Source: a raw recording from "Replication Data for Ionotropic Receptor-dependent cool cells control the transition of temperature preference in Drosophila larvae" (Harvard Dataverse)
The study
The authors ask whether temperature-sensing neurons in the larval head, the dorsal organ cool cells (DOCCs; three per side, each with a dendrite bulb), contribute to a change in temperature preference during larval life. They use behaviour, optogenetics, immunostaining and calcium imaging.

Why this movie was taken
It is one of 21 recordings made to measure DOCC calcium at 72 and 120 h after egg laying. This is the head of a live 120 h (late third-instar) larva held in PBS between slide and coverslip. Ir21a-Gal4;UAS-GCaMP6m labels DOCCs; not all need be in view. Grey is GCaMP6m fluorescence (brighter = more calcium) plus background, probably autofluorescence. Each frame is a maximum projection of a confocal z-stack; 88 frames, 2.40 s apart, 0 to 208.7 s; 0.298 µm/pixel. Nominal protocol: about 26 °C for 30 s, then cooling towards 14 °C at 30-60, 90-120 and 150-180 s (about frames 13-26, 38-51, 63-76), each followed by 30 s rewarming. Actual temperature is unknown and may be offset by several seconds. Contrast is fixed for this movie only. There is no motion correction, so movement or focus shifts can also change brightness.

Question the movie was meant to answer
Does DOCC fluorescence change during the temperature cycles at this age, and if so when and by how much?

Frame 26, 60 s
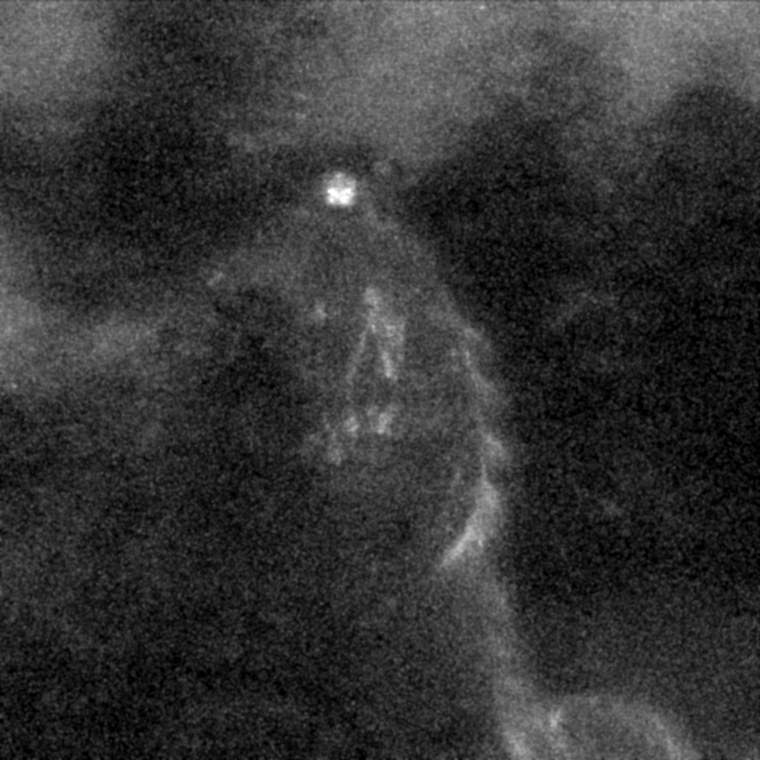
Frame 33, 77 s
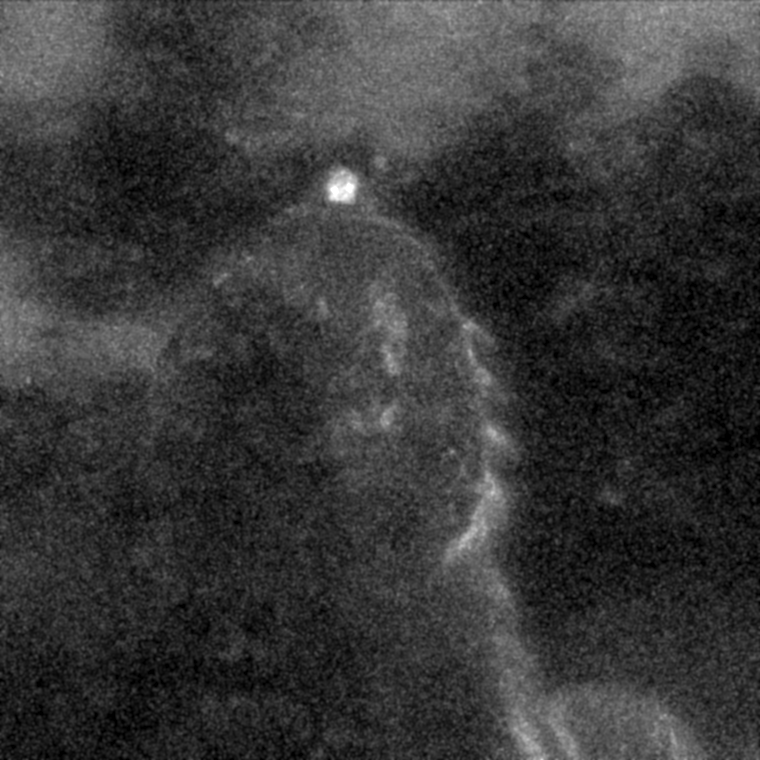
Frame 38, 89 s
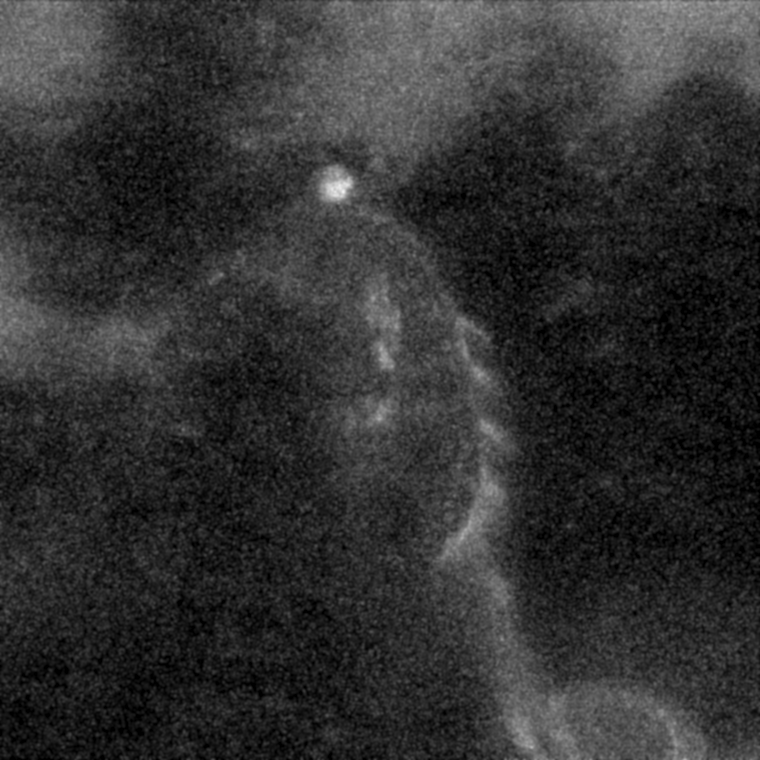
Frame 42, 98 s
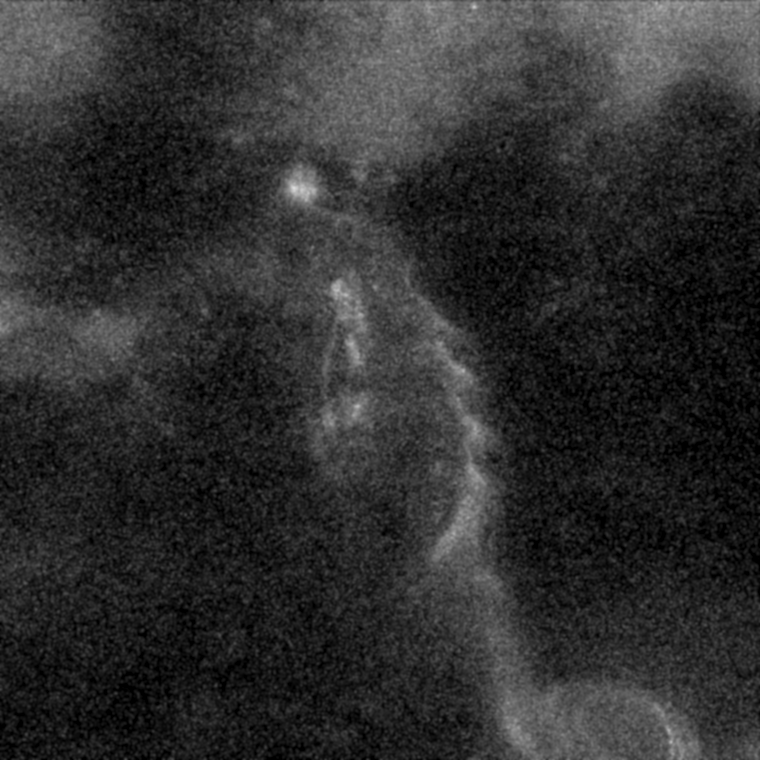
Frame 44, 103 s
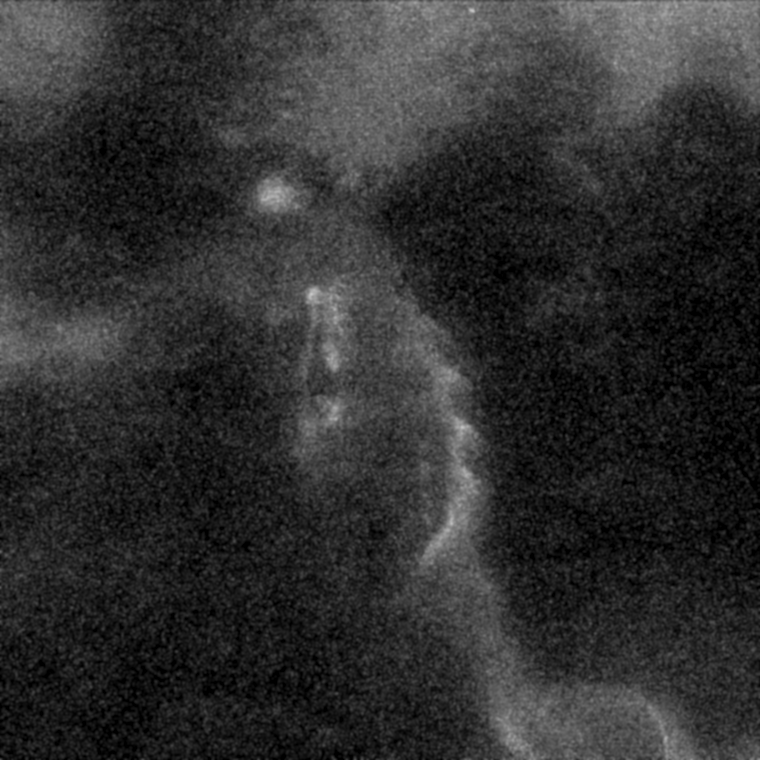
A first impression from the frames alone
A transient spot after every cooling may be the dendrite bulb of another cool cell, visible only when the warm focus and raised calcium overlap. Seen: the spot is sharp at 60-70 s, faint at 77 s and gone by 82 s; it is present at 118-130 s and gone by 137 s; it is bright at 180-185 s, faint at 190 s and essentially gone by 192 s. It is not evident in the warm view at 0-22 s or late in rewarming (82, 139-142, 197-209 s), so the warm focus alone does not explain it as the notes imply. It appears with the focus return and fades at about the time the cool cell's process fades. Inference: it may be a GCaMP-filled bulb lying outside the imaged depth in the cold. It would show only in the seconds when the warm focus has returned but calcium is still high. A faint spot near the same place at 106 s, mid-cooling with the head bent, fits tilt bringing it into view. Its size is similar to the knob's. Rival readings are a brief warming-triggered response of a different cell, or an autofluorescent speck crossing focus as depth overshoots. If it is a bulb, a depth-blind reading would wrongly class it as warming-activated.

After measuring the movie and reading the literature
Cool-cell tip probably comes into focus after cooling
A small spot that is brightest just after each of three coolings is probably the sensory tip of a cool-sensing neuron, seen well only when the microscope's focus has shifted back with rewarming but the cell's calcium signal has not yet faded.

Larval cool cells raise calcium on cooling and lose it on warming (reported). Here a small spot seems to do the opposite, being brightest just after 3 of 3 coolings. Is it a warming response, a speck, or a cool cell's tip revealed by focus?

What could not be tested comes first. Depth is lost in the projections, and there is no calcium-insensitive marker or Gal4-free larva. The spot's cell is not identified: a second process points at it but cannot be traced to it.

The spot is real. Its contrast is 198, 139 and 201 after the three coolings, against null 95th percentiles near 30 and 35 in the initial warm period.

Cooling shifts the image plane in all three cycles and also raises calcium. Warm focus alone does not make the spot: in cycle 1, with similar non-neural focus indices, it reads 40, 217 and 110 as the cool cell's process reads 33, 89 and 45.

The best test against a warming response is in the cold, before focus returns. In cycle 3 the spot rises by 61, more than any null site, and in cycle 2 by 32 (null fraction 0.018). In cycle 1 the rise is 17 (0.047) and does not follow the process (r = -0.44). So this is 2 of 3.

Two measurements weaken the case. The spot and process both fade on rewarming, but this is mainly a shared trend: frame-to-frame changes correlate at 0.03, -0.10 and -0.34. The spot also reaches half its height 2.4-4.8 s after the process.

The strongest support is a sister movie. In 6_18_1504 both bulbs, joined by visible dendrites to cool-cell bodies, brighten when focus returns in 3 of 3 cycles, about tenfold in the first and 3- to 6-fold later, although the bodies are already bright. They too outlast their bodies, although clipping limits that comparison. One cell in 6_18_1345 behaves likewise. In 3 of 5 movies some tips are already visible in the cold, as expected if depth decides.

Projection is central: a maximum projection over a fixed z-range that shifts relative to the animal can by itself turn a cooling-responsive bulb into an apparent after-cooling flash. The blur, gamma and fixed contrast cannot create the spot. The authors' autofocus was meant to cancel thermal drift; here a residue appears to remain.

So the first reader's inference is the best one, at about 80%, for one spot in one animal. Its value is a caution: bulb brightness in recordings with this shift should not be read as calcium timing. The nearest paper opened, PMC8055001, reports the bulbs, the cool responses and the drift correction; the passages read do not mention this effect.

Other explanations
Autofluorescent speck crossing focus as depth overshoots (about 9%): predicts no link with calcium. Against: frames 26-31 and 32-36 have similar focus indices while the spot halves, and it rises in the cold in 2 of 3 cycles. For: cycle 2 fading is as well explained by focus (r with the fold-texture index 0.88), and fine overshoot is not excluded.
Warming-triggered response of another cell, or an extra rise of the bulb itself at rewarming (about 7% together): predicts no rise in the cold. Against: the rise before focus return in cycles 2 and 3; Ir21a-Gal4 is described as DOCC-specific. For: the spot fades 2.4-4.8 s later than the process, and cycle 1 has no clear cold rise.
Bulb or branch of the same cell rather than another cell: a sub-case of the leading explanation. Paired bulbs occur in 6_18_1345, but 15 um from the knob makes this less likely. Not excluded.
Noise or a display artefact (<1%): excluded by the matched null sites. The remaining few percent is something not listed.

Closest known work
Nearest: PMC8055001 (opened). Same: the neurons, bulbs, cool responses and thermal focus drift as a recognised problem. What is left: a residual focus shift in these recordings that makes a bulb look brightest after cooling, seen in this movie and 2 of 5 others.
PMC4851551 (opened at passages): Ir21a-Gal4 labels three DOCCs with dendritic bulbs that respond to cooling; no passage on focus was returned.
PMC11459462 (opened at passages): A- and B-type DOCCs differ in dynamics; not about bulbs or focus.
PMC9701816 (opened at passages): DOCCs versus warm cells, separate drivers, same focus correction.
PMC10641456 (opened at passages): volumetric DOCC imaging across stages; no matching report.
PMC4299240 (Klein 2015): tried, not in the open collection.

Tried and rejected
Decay correlation with the process as evidence: dropped after detrending and differencing. Pooled cold test p = 1e-5: not relied on, because frames are not independent and cycle 1 alone is weak. 'Tenfold' rise of control bulbs: true of cycle 1 only; about 3- to 6-fold later. Tracing a dendrite to the spot: lower part seen, upper part only suggestive. Search for thermal focus artefacts: nothing relevant. Frame 29 of 6_18_1504 is a dark frame (mean 15.9) with failed registration; ignored.

